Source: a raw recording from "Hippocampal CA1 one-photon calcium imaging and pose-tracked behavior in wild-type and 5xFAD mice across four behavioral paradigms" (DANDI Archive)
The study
A data collection of 201 sessions from 47 mice in three open-field paradigms and a contextual fear task, made for asking how CA1 cells represent place, movement, objects and context across days, genotypes and treatments (saline or MK-801).

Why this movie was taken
It samples session 1 of the fear task, a 5-min first exposure to the chamber. Shock and injection come a week later, so neither has occurred in this task. Mouse F20 is a female 5xFAD hemizygote (amyloid model of Alzheimer's disease), 11 months old, freely moving, later in the saline group. Dorsal CA1 is imaged through a GRIN lens with a head-mounted miniscope; viral GCaMP6s brightens as calcium rises. Left: fluorescence, fixed contrast. Right: local dF/F above each pixel's 30th percentile, diffuse background removed, black 0 to white +37.6%; field-wide changes show only on the left. The clip covers 59.43 s from 75 s into the session: 178 frames, about 0.34 s apart, each averaging 10 raw frames, so fast events are blurred. Pixels 2.5 µm; rigid motion correction, no bleaching correction. Scored freezing (1 s or more): 15.4-16.4, 45.7-47.3, 51.6-54.3 s. The behaviour video is not shown.

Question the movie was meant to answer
Which spots in the field change brightness, when, and does this relate to movement or freezing?

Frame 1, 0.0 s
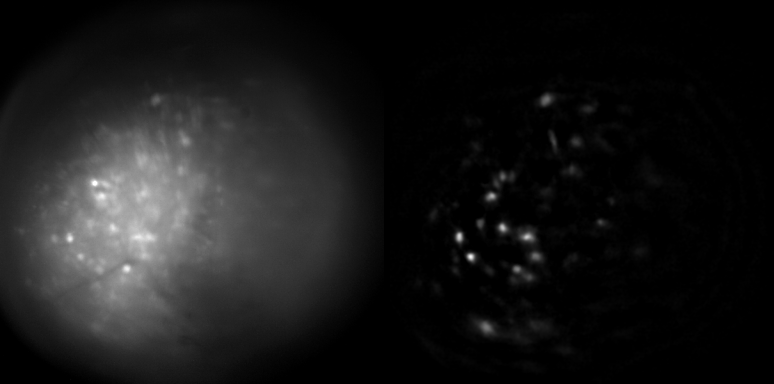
Neurons of dorsal CA1, presumably mostly pyramidal cells, are sparsely active as this mouse explores a chamber she first met 75 s earlier. The viral CAG promoter is ubiquitous [PMC12536318], so some lit cells could be interneurons. When such a cell fires, especially in bursts, calcium enters through voltage-gated channels and GCaMP6s brightens, then fades over a second or more as calcium is cleared, so each glow reports recent firing rather than single spikes. In other work, CA1 cells fire at particular places, mostly during movement, and different subsets together represent a context; inhibition keeps most cells quiet at any moment. Amyloid models often show some hyperactive cells, in APP/PS1 mice during exploration but not at rest [PMC9723144], but one mouse without a control cannot show that here. No shock has been given, so any freezing is not a memory of it in this task.

Right now about a dozen cell bodies are raised above their own baselines, scattered through the well-labelled tissue on one side of the lens; the other side is dim, probably poorly labelled or out of focus, so its silence says little. One of the brightest cells in raw fluorescence barely registers in dF/F, so its brightness reflects a high baseline rather than a transient. A thin streak may be a dendrite or a shifting vessel edge. The mouse is not in scored freezing and a body-motion index shows her moving, although her position and running speed are unknown.

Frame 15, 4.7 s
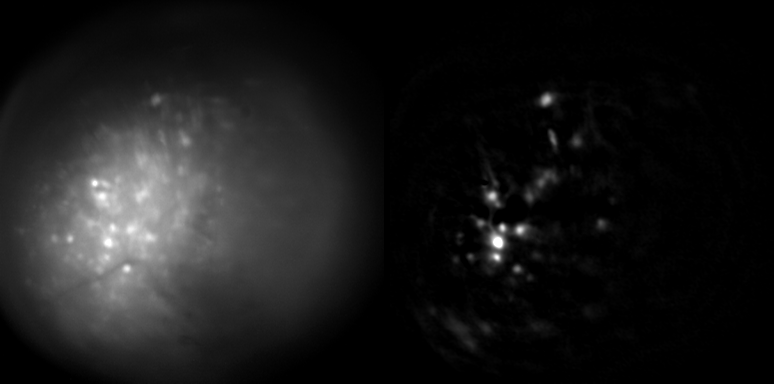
Firing in CA1 passes from one small set of cells to another, as expected if different pyramidal neurons are recruited in turn while inhibition holds most others down. Two cells near the edge of the labelled tissue that were bright at first fade over several seconds, while two neighbours in the centre brighten by 1.7 s and stay high to about 4 s. That plateau outlasts a single brief burst, so they probably kept firing.

Between 4.0 and 4.4 s, one cell just beside this pair jumps from a faint glow to the strongest signal in the field, clearly visible in raw fluorescence too, which suggests an intense burst. In the same 0.3 s a second cell about 120 µm away, already active at the start and since fading, flares again to near the top of the scale; light scattered from the first is unlikely to reach so far. The cell touching the burst cell also brightens, though some of that may be scattered light. Thin lines run between the two flaring cells and beyond; they could be calcium-filled dendrites of either, or vessel edges outlined by brighter tissue. No freezing is scored here, and without her position place-related firing remains a guess.

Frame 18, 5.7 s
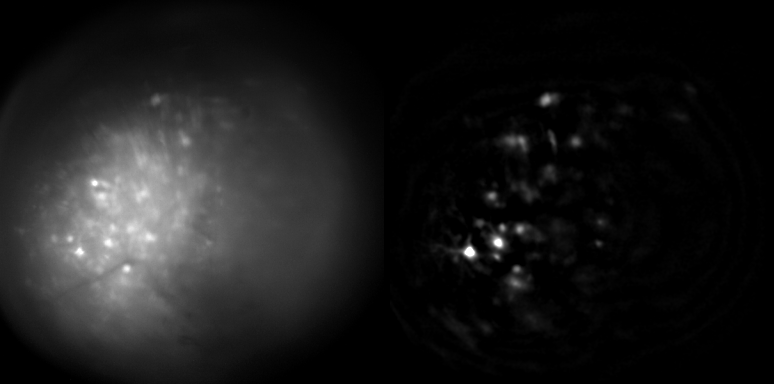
A second neuron, near the outer edge of the labelled tissue, fires what is probably an intense burst. It is barely above baseline at 5.0 s, reaches the top of the dF/F scale by 5.4 s, holds there at 5.7 s, and stands out in raw fluorescence too. Fine branches radiating from its body light up with it, so these are very likely dendrites. Back-propagating spikes probably open calcium channels along them, though local dendritic spikes could contribute. The branches could be a pyramidal cell's basal dendrites, but an interneuron is possible; so fast a rise makes an astrocyte less likely.

The earlier burst cell stays bright, while the thin lines beside it and several neighbouring cells fade, consistent with calcium clearance after firing slows. That makes dendrites somewhat likelier than vessel edges for those lines. Two broader, blurred patches brighten, probably cells or processes out of focus. No freezing is scored, and what drove the burst is unknown.

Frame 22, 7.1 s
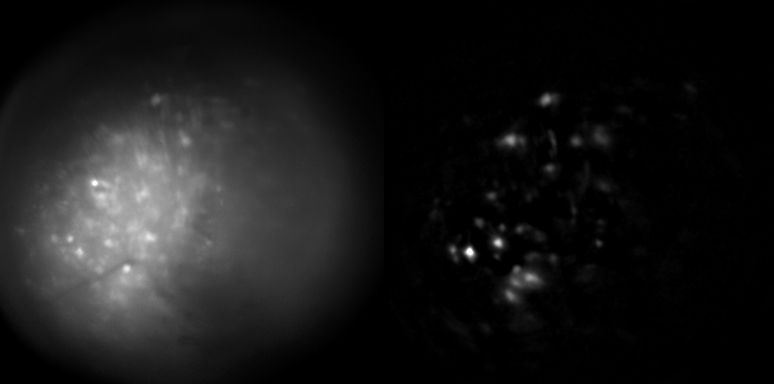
The second burst neuron loses its dendritic signal well before its cell body dims: most of its fine branches have faded by 6.0 s, while the soma is still near the top of the scale at 7.1 s. Thin dendrites have a high surface-to-volume ratio, so they usually clear calcium faster than the soma. Continued somatic firing could add to the difference, and weak branch signals also sink into the background sooner.

Firing meanwhile recruits new cells. One or two small bodies just outside this neuron brighten by 6.0 s and persist. Near the dark vessel, a group builds up stepwise: one patch was already active, a second rises from 6.0 to 6.4 s, and a third joins by 6.7 s. Such staggered onsets fit separate neurons firing in turn better than one shared flash, though their blurred light overlaps. The first burst cell declines slowly. No freezing is scored, so this turnover cannot be tied to it.

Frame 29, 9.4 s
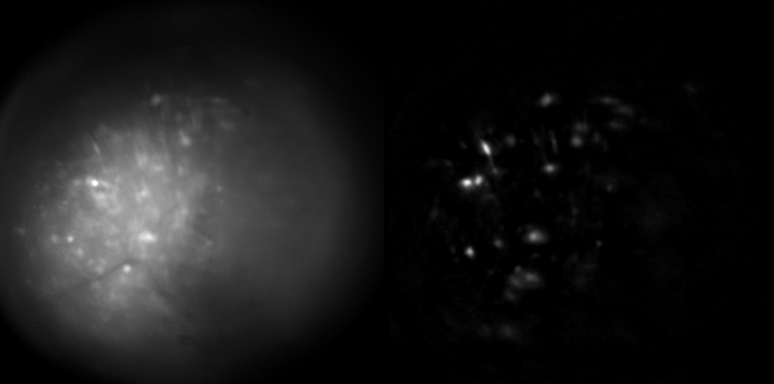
CA1 recruits another sequence of cells while the earlier bursts decay. One neuron above the centre of the labelled tissue rises between 7.1 and 7.4 s, holds to about 8.1 s, then fades slowly. A cell in the centre climbs more gradually from 7.7 to 8.4 s, so its firing probably built up over several bins. By 8.7 s a spot about 15 µm from the middle of the high-baseline cell flares, and a second one farther out follows at 9.1 s. The high-baseline cell itself rises much less, so these are probably two of its neighbours, although slight tissue shift can exaggerate changes around so bright a cell.

At 9.1 s a spindle-shaped body also lights up, with a thin process running from it toward that pair. This is probably a neuron seen side-on with a calcium-filled dendrite, pyramidal or interneuron; contact with the pair cannot be inferred.

The second burst soma, its neighbours and the group by the vessel all dim, consistent with reduced firing and calcium clearance. No freezing is scored.

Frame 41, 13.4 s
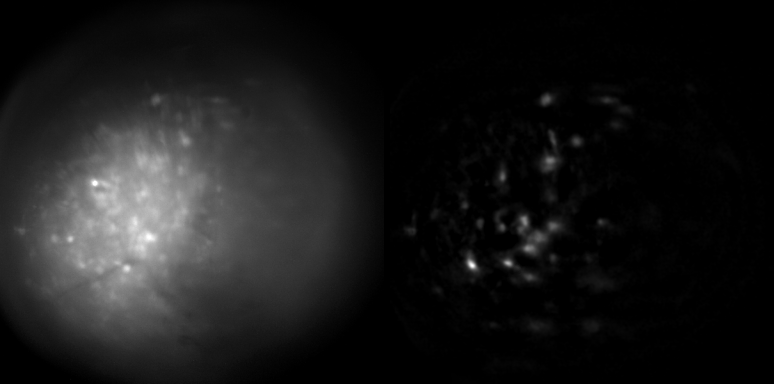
CA1 activity goes from a lull to a wider recruitment. Until about 11 s the flaring pair and the spindle-shaped cell fade, as expected when firing slows and calcium is cleared. By 11.4 s an elongated body lights up near the end of the spindle cell's process. It peaks around 12.1 s, after the spindle has mostly dimmed, so it is probably a second neuron rather than spread along the same dendrite.

The group by the vessel brightens again at 12.1 s, then becomes a streak at 12.8 s. This could be neighbouring cells or a dendrite, but the streak lies along a vessel edge, where slight movement can mimic activity. By 13.4 s a compact cell beside the second burst soma flares, and a cluster of patches and partial rings appears in the centre. Several neurons probably fire close together, but the raw tissue also looks brighter and the vessel less distinct, so a focus shift may contribute. All this precedes scored freezing by about 2 s or more, which alone does not link them.

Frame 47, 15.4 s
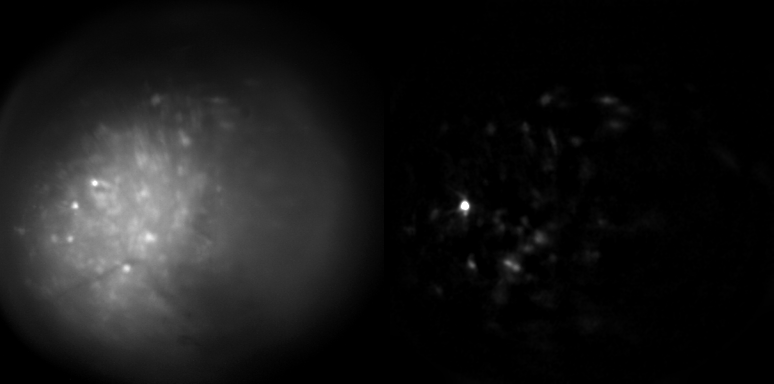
A third neuron, nearer the outer edge of the labelled tissue, fires what is probably an intense burst. It goes from near baseline at 13.4 s to the top of the dF/F scale at 13.8 s, and stands out in raw fluorescence. Its radiating dendrites fill with calcium together with the soma, then largely fade by 15.1-15.4 s while the soma stays saturated. This repeats the second burst neuron's pattern and again fits faster clearance in thin branches, although continued somatic firing is possible.

The central cluster, the compact cell beside the second burst neuron and the diffuse tissue glow all fall together from about 14 s. Their shared decline could be calcium clearance after a brief rise in population activity, or recovery from the suspected focus shift. By contrast, a paired patch near the vessel persists and sharpens.

Scored freezing begins only at 15.4 s, so the burst started about 1.6 s earlier, probably before the mouse was still. This single sequence cannot show a link.

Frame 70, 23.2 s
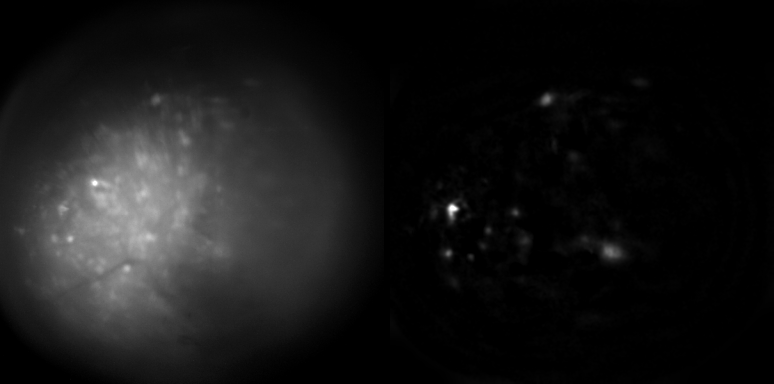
CA1 neurons fire in a run of brief, staggered events, one or two strong at a time, as expected when inhibition restrains the rest. A cell about 90 µm from the third burst neuron rises at 16.1 s, inside the scored freezing bout, and peaks at 16.5 s with fine rays that may be dendrites. Another nearer the vessel flares by 17.1 s, as the first is fading. Two central cells follow, one by 19.5 s and a second by 20.1 s, and both then decline. The third burst soma fades gradually but stays visible at 20.5 s, so a large calcium load or trailing spikes probably prolong its signal.

From 21.2 s a close but spatially offset neighbour of that soma becomes active, then bursts by 21.8 s with fine branches radiating from it; at 23.2 s its body stays bright while those branches are fainter, again dendrites dimming first. A broad glow beyond the well-labelled tissue probably comes from an out-of-focus cell, so that dim side is not wholly silent.

The freezing bout ended at 16.4 s. One strong event began while the mouse was still and most followed afterward, with similar turnover before, so no link is evident.

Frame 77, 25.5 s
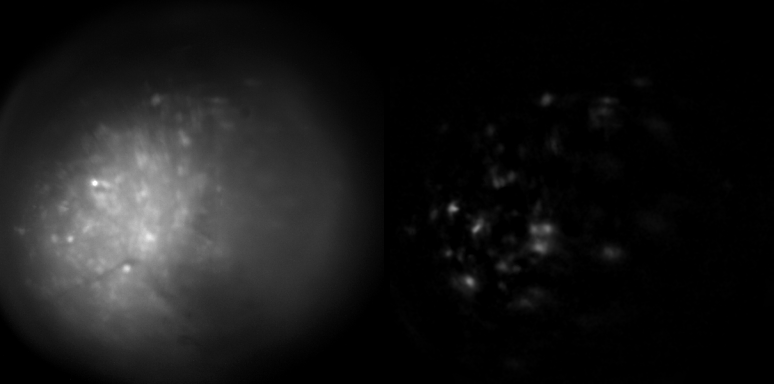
CA1 shifts from a few strongly active cells to a wider, stepwise recruitment. A compact cell above the centre of the labelled tissue is up by 23.5 s and fades after 24.2 s, as a broader patch just beside it rises to stand out by 24.8 s. The offset positions and reversed timing suggest a second neuron or small group. Patches near the vessel also brighten by 24.8 s, then a central group emerges at 25.2 s and strengthens into several adjoining spots at 25.5 s, visible in raw fluorescence too. An elongated body and a spot at the vessel join last. Shared excitatory drive or briefly weaker inhibition could recruit such neighbours, but the blurred outlines and the vessel edge leave room for slight focus or tissue shift.

The latest burst soma and the out-of-focus cell decline gradually over about 2 s, consistent with slowing firing and calcium clearance. No freezing is scored, so this widening, like the one around 13 s, needs no freezing to accompany it.

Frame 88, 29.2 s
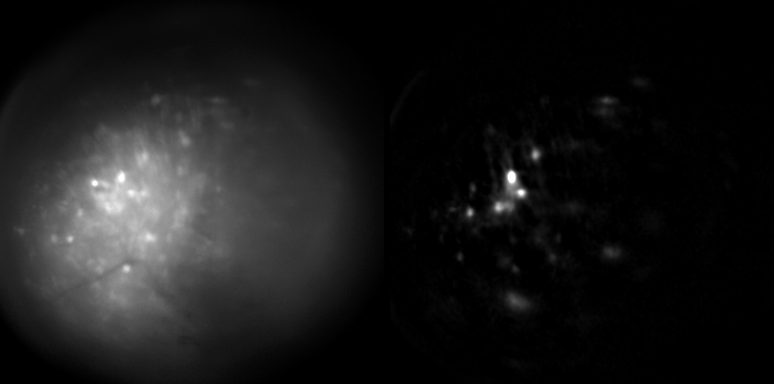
One CA1 neuron near the high-baseline cell probably fires two bursts about 3 s apart, a clear case of a strongly active cell being re-engaged before its calcium has cleared. Its soma goes from near baseline to the top of the scale by 25.9 s, with thin processes, likely dendrites, running from both ends. These are mostly gone by 26.9 s, while the soma dims steadily to about half scale at 28.5 s, then jumps at 28.9 s and saturates again by 29.2 s. Renewed input, such as a place field still being crossed, could drive this, but the mouse's position is unknown.

Other cells join in sequence: one adjacent and another farther off flare by 28.5 s, just before its second burst, then a patch on its other side by 29.2 s. Shared input or local disinhibition is possible. The glow between them is probably partly scattered light, and a faint arc at the lens edge hints at slight movement, so the new streaks are uncertain dendrites.

Earlier, the central group fades by 27.9 s, while the out-of-focus cell brightens again and declines slowly. No freezing is scored.

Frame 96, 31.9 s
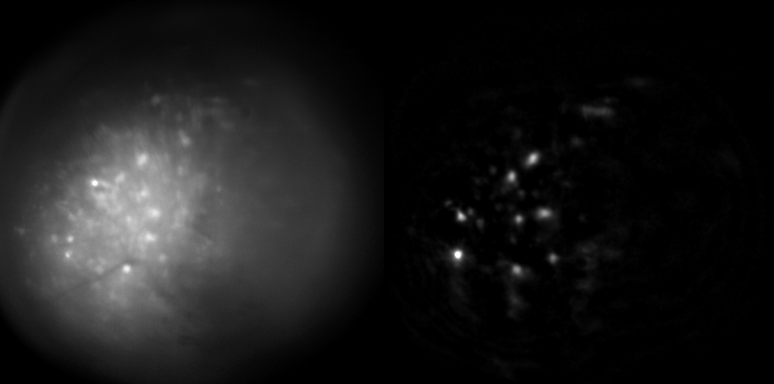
CA1 activity moves from one tight cluster to separate cells spread across the labelled tissue. The twice-active neuron and its neighbours peak together around 29.5 s, but the glow and thin streaks around them have largely gone by 30.2 s, while the soma fades over the next 2 s. This fits faster clearance in dendrites, or the loss of scattered light as the neighbours dim.

As that cluster declines, an outlying pair stands out by 29.5 s and a small central cell by 30.2 s. A broader cell beside that one steps up to about half scale between 30.9 and 31.2 s, then holds level to 31.9 s, as if firing at a steady moderate rate. Just above the cluster, the already active cell brightens again by 30.6 s with a slightly shifted, tilted outline, so an overlapping second neuron may contribute.

At 31.9 s a compact cell near the outer edge probably begins an intense burst, rising from faint to saturated in one bin, with faint rays that may be dendrites. Streaks below the vessel change shape together, so slight movement or focus shift is likelier there. No freezing is scored.

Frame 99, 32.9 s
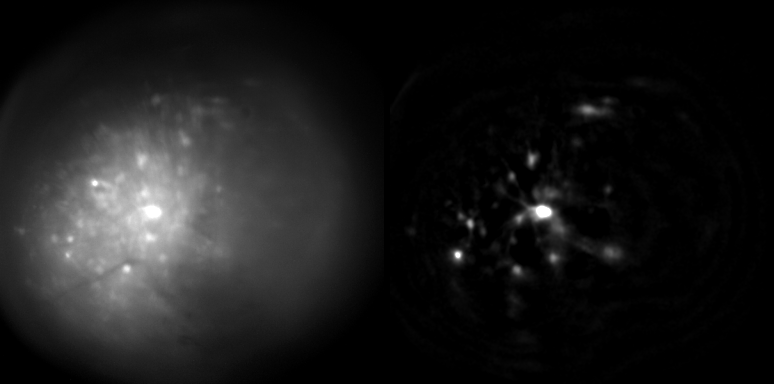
The central neuron that had been moderately active since about 30.9 s erupts into the most extensive cell-wide calcium signal so far. Its soma saturates by 32.2 s, plain in raw fluorescence too, and by 32.6 s fine dendrites radiate in several directions, still lit at 32.9 s. The change is abrupt: its signal had been level for about 0.7 s, then more than doubled within one bin, which suggests a switch from modest firing to intense bursting rather than a steady ramp. In other work, dendritic plateau potentials in CA1 drive such bursts and can create place fields, but somatic calcium alone cannot identify one [PMC12483510].

A thicker, blurred process extends toward the poorly labelled side, where a broad spot appears at 32.9 s. It could be a large dendrite leaving focus or a separate deep cell. Dark gaps around the soma may come from background removal, so they do not show inhibited neighbours.

The compact outer cell stays bright after its faint rays fade, while a small body near it and an elongated one far above brighten at 32.9 s. No freezing is scored.

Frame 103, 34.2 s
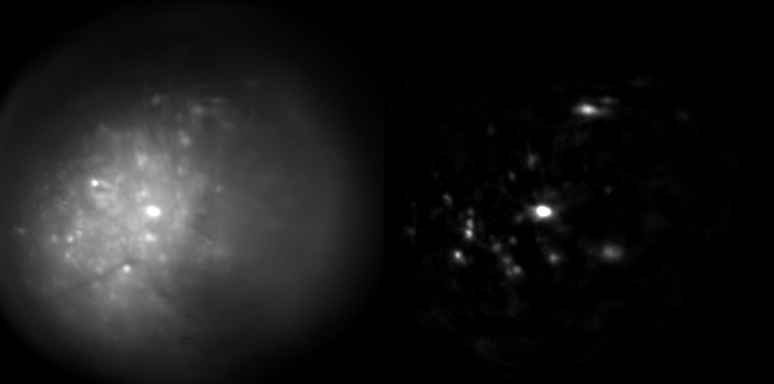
The central neuron loses its dendritic calcium while its soma stays saturated, the same order seen after the earlier intense bursts. Its fine branches fade progressively from 33.2 s and are nearly gone by 34.2 s. The thicker process toward the poorly labelled side fades too, but the broad spot at its end persists, so that spot is now more likely a separate, out-of-focus cell than part of the dendrite.

CA1 meanwhile recruits smaller groups as this burst winds down. The elongated cell far above surges by 33.2 s, then dims slowly. Two bodies near the vessel join an already active one at 33.2 s, and another beside them follows by 33.9 s. Near the compact outer cell, which is fading, a column adds bodies in steps, with its lowest member brightest from 33.9 s. These staggered onsets suggest several neurons firing in turn, perhaps through shared input, although slight movement at the vessel could contribute there. No freezing is scored.

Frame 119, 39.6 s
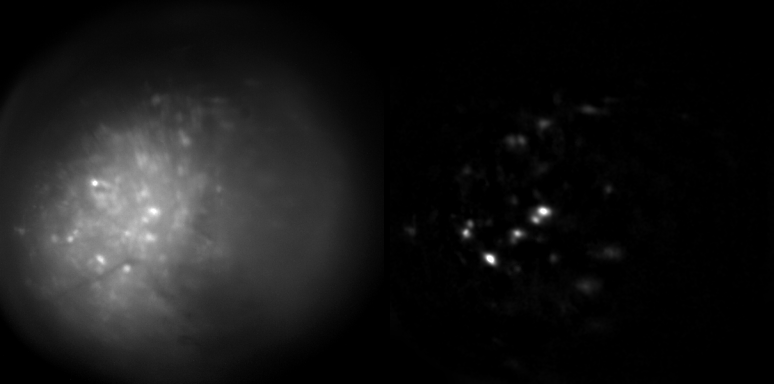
Three CA1 neurons enter probable intense bursts within about 1 s, comparable with the cluster near 28.5-29.5 s but spread over more widely separated cells. An immediate neighbour of the central neuron saturates between 35.3 and 35.6 s, distinct from it in raw fluorescence too. A cell near the vessel follows between 35.6 and 35.9 s, and by 36.6 s a body in the outer column joins. Fine branches radiate from these last two and are mostly gone by 37.9 s, again consistent with faster dendritic clearance. Shared excitation or briefly weaker inhibition could align the bursts, as could chance.

The central soma, bright since 32.2 s, outlasts its newer neighbour, which is clearly dimmer by 39.6 s. Continued firing, a larger calcium load or more indicator could explain this.

Recruitment then turns sparser: a cell between centre and vessel flares at 38.3-38.6 s, and the column's lowest member brightens again at 38.9 s, already fading by 39.6 s. Broad glows below the vessel and toward the dim side are probably out-of-focus activity, though slight movement may contribute. No freezing is scored.

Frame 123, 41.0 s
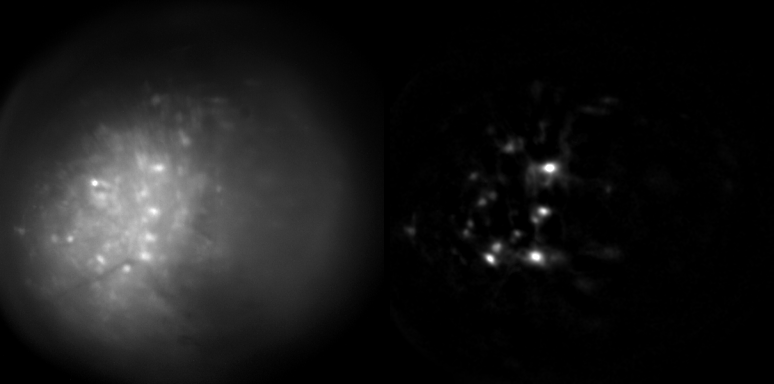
Two well-separated CA1 neurons surge almost together, the closest pairing of strong bursts so far. One lies above the central pair, the other below it near the vessel. Both are faint at 40.6 s and saturated by 41.0 s, and both show in raw fluorescence. At this distance, light scattered from one cannot explain the other. Shared excitation or briefly weaker inhibition could align them, as could chance.

The upper cell's branches brighten with its soma, including a long process running away from the pair, so calcium probably rises through much of its dendritic tree. A thin line from the lower cell toward the pair is probably a dendrite, but contact cannot be inferred. A small body beside the still-bright vessel cell also joins by 41.0 s.

Before this, recruitment was modest: two outer cells brightened by 40.0 and 40.3 s. The central soma, the vessel cell and the out-of-focus patches slowly dim, consistent with calcium clearance. No freezing is scored, and the next bout is almost 5 s away.

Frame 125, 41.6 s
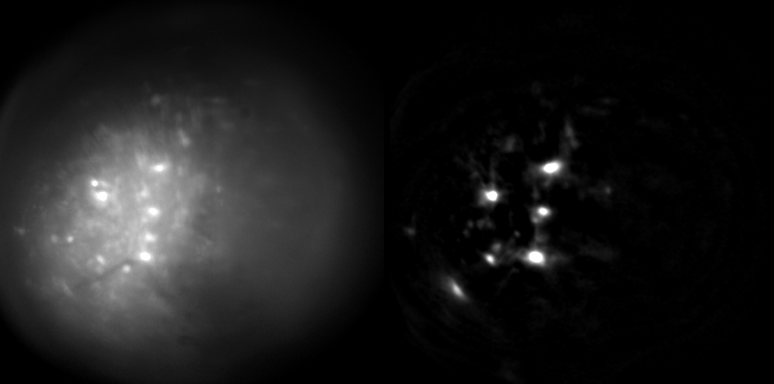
CA1 adds a third intense burst within about 0.7 s of the first two, making this the tightest clustering of strong events so far. A neuron some 40 µm from the high-baseline cell goes from faint patches at 41.0 s to saturation by 41.3 s and stands out in raw fluorescence. Several fine branches fan out from one side of its soma and remain lit at 41.6 s, so calcium is probably rising in its dendrites too. It sits within a cell's breadth of the neuron that was active at 0.0 s and flared at 4.4 s, so it is very likely that cell firing again, and not the twice-active neuron of 26-29 s, which lies about 65 µm away. Three separated bursts make shared excitation or briefly weaker inhibition more plausible, without ruling out chance.

An elongated body near the lens edge, beyond the vessel, rises more gradually over both bins. It is probably a neuron stretched by edge blur, although nearby faint arcs suggest slight movement.

The two earlier burst somata stay saturated, while the upper cell's curved process breaks into a patchier streak. No freezing is scored.

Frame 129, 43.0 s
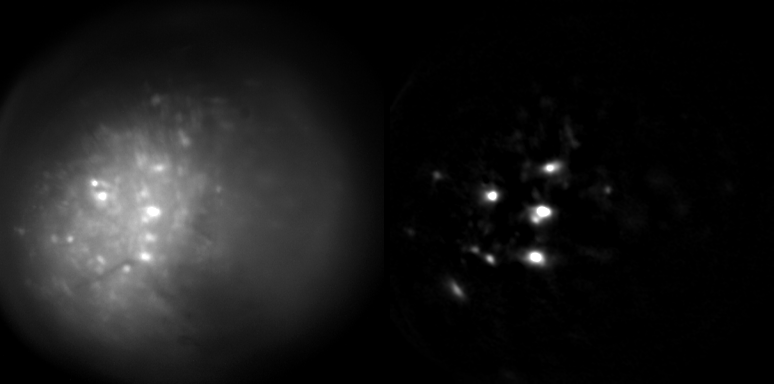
The central neuron, still glowing from its earlier activity, is driven into what is probably another intense burst, making it the fourth strong event within about a second. Its soma had shrunk to a small bright core by 41.6 s, then swells and saturates at 42.0 s, also clearly in raw fluorescence, and stays so to 43.0 s. Short processes, probably dendrites, flare on one side and fade by 43.0 s. Its touching neighbour brightens over 42.0-42.3 s; shared input could re-engage both, but light spilling from the larger cell probably contributes. Repeated firing now better explains why the central soma stayed bright for so long.

The cell beside the high-baseline neuron loses its fanned branches by 43.0 s while its soma stays saturated, and the upper burst cell shrinks as calcium clears. The lower one barely dims, perhaps because it is still firing. Two weaker cells, one near the vessel and one toward the outer edge, stand out at 43.0 s. No freezing is scored.

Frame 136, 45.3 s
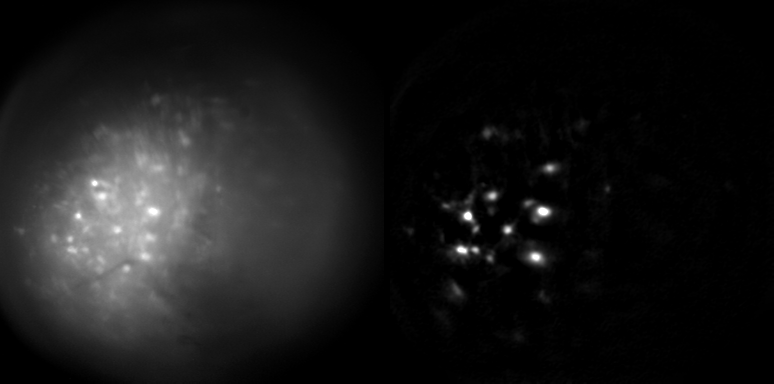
CA1 recruits a new set of neurons while most of the 41-42 s bursts decay. A weak cell in the outer group near the vessel strengthens first, by 43.3-43.6 s, and a patch beside the central pair appears at 43.6 s. Then, from 45.0 to 45.3 s, three more cells surge. One, between the central neuron and the lower burst cell, is already up at 45.0 s with thin lines, probably dendrites, running from it. By 45.3 s a neuron below the high-baseline pair saturates with branches radiating from its body, and a separate neighbour of the outer vessel cell joins. The first two show clearly in raw fluorescence, so real bursts are likely. Shared excitation or weaker inhibition could align them, although a faint lens-edge arc hints at slight movement.

The upper burst cell and the one beside the high-baseline cell dim steadily, while the central soma stays saturated, probably through continued firing or a larger calcium load.

Scored freezing starts at 45.7 s, just after this surge, but similar clusters occurred around 36 and 41 s without freezing, so no link is shown.

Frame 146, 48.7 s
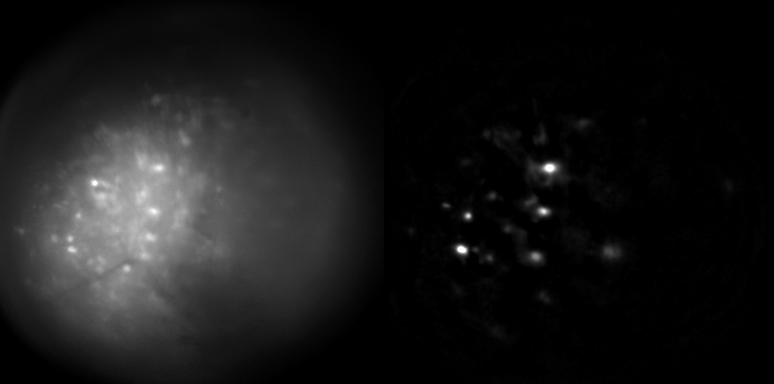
CA1 passes through a relative lull that overlaps the scored freezing bout (45.7-47.3 s), after a last strong burst around its onset. The outer cell near the vessel, already active, swells into what is probably an intense burst by 46.0 s. Its radiating branches largely fade by 47.0 s while its soma stays saturated, again fitting faster dendritic clearance.

Most other active somata then dim smoothly, including the central neuron, as firing slows and calcium is cleared. CA1 is not silent, though: a broad, probably out-of-focus cell at the poorly labelled side appears by 47.0 s, still within the bout, then fades slowly.

The lull outlasts freezing to about 48.0 s. By 48.7 s the upper burst cell from 41 s saturates again, visible in raw fluorescence, with a hazy surround of possible dendrites or scattered light; blurred streaks above could partly reflect movement. Renewed input probably re-engaged it. Stillness may reduce recruitment, but similar lulls occurred without freezing, and slow GCaMP6s decay hides exactly when firing stopped.

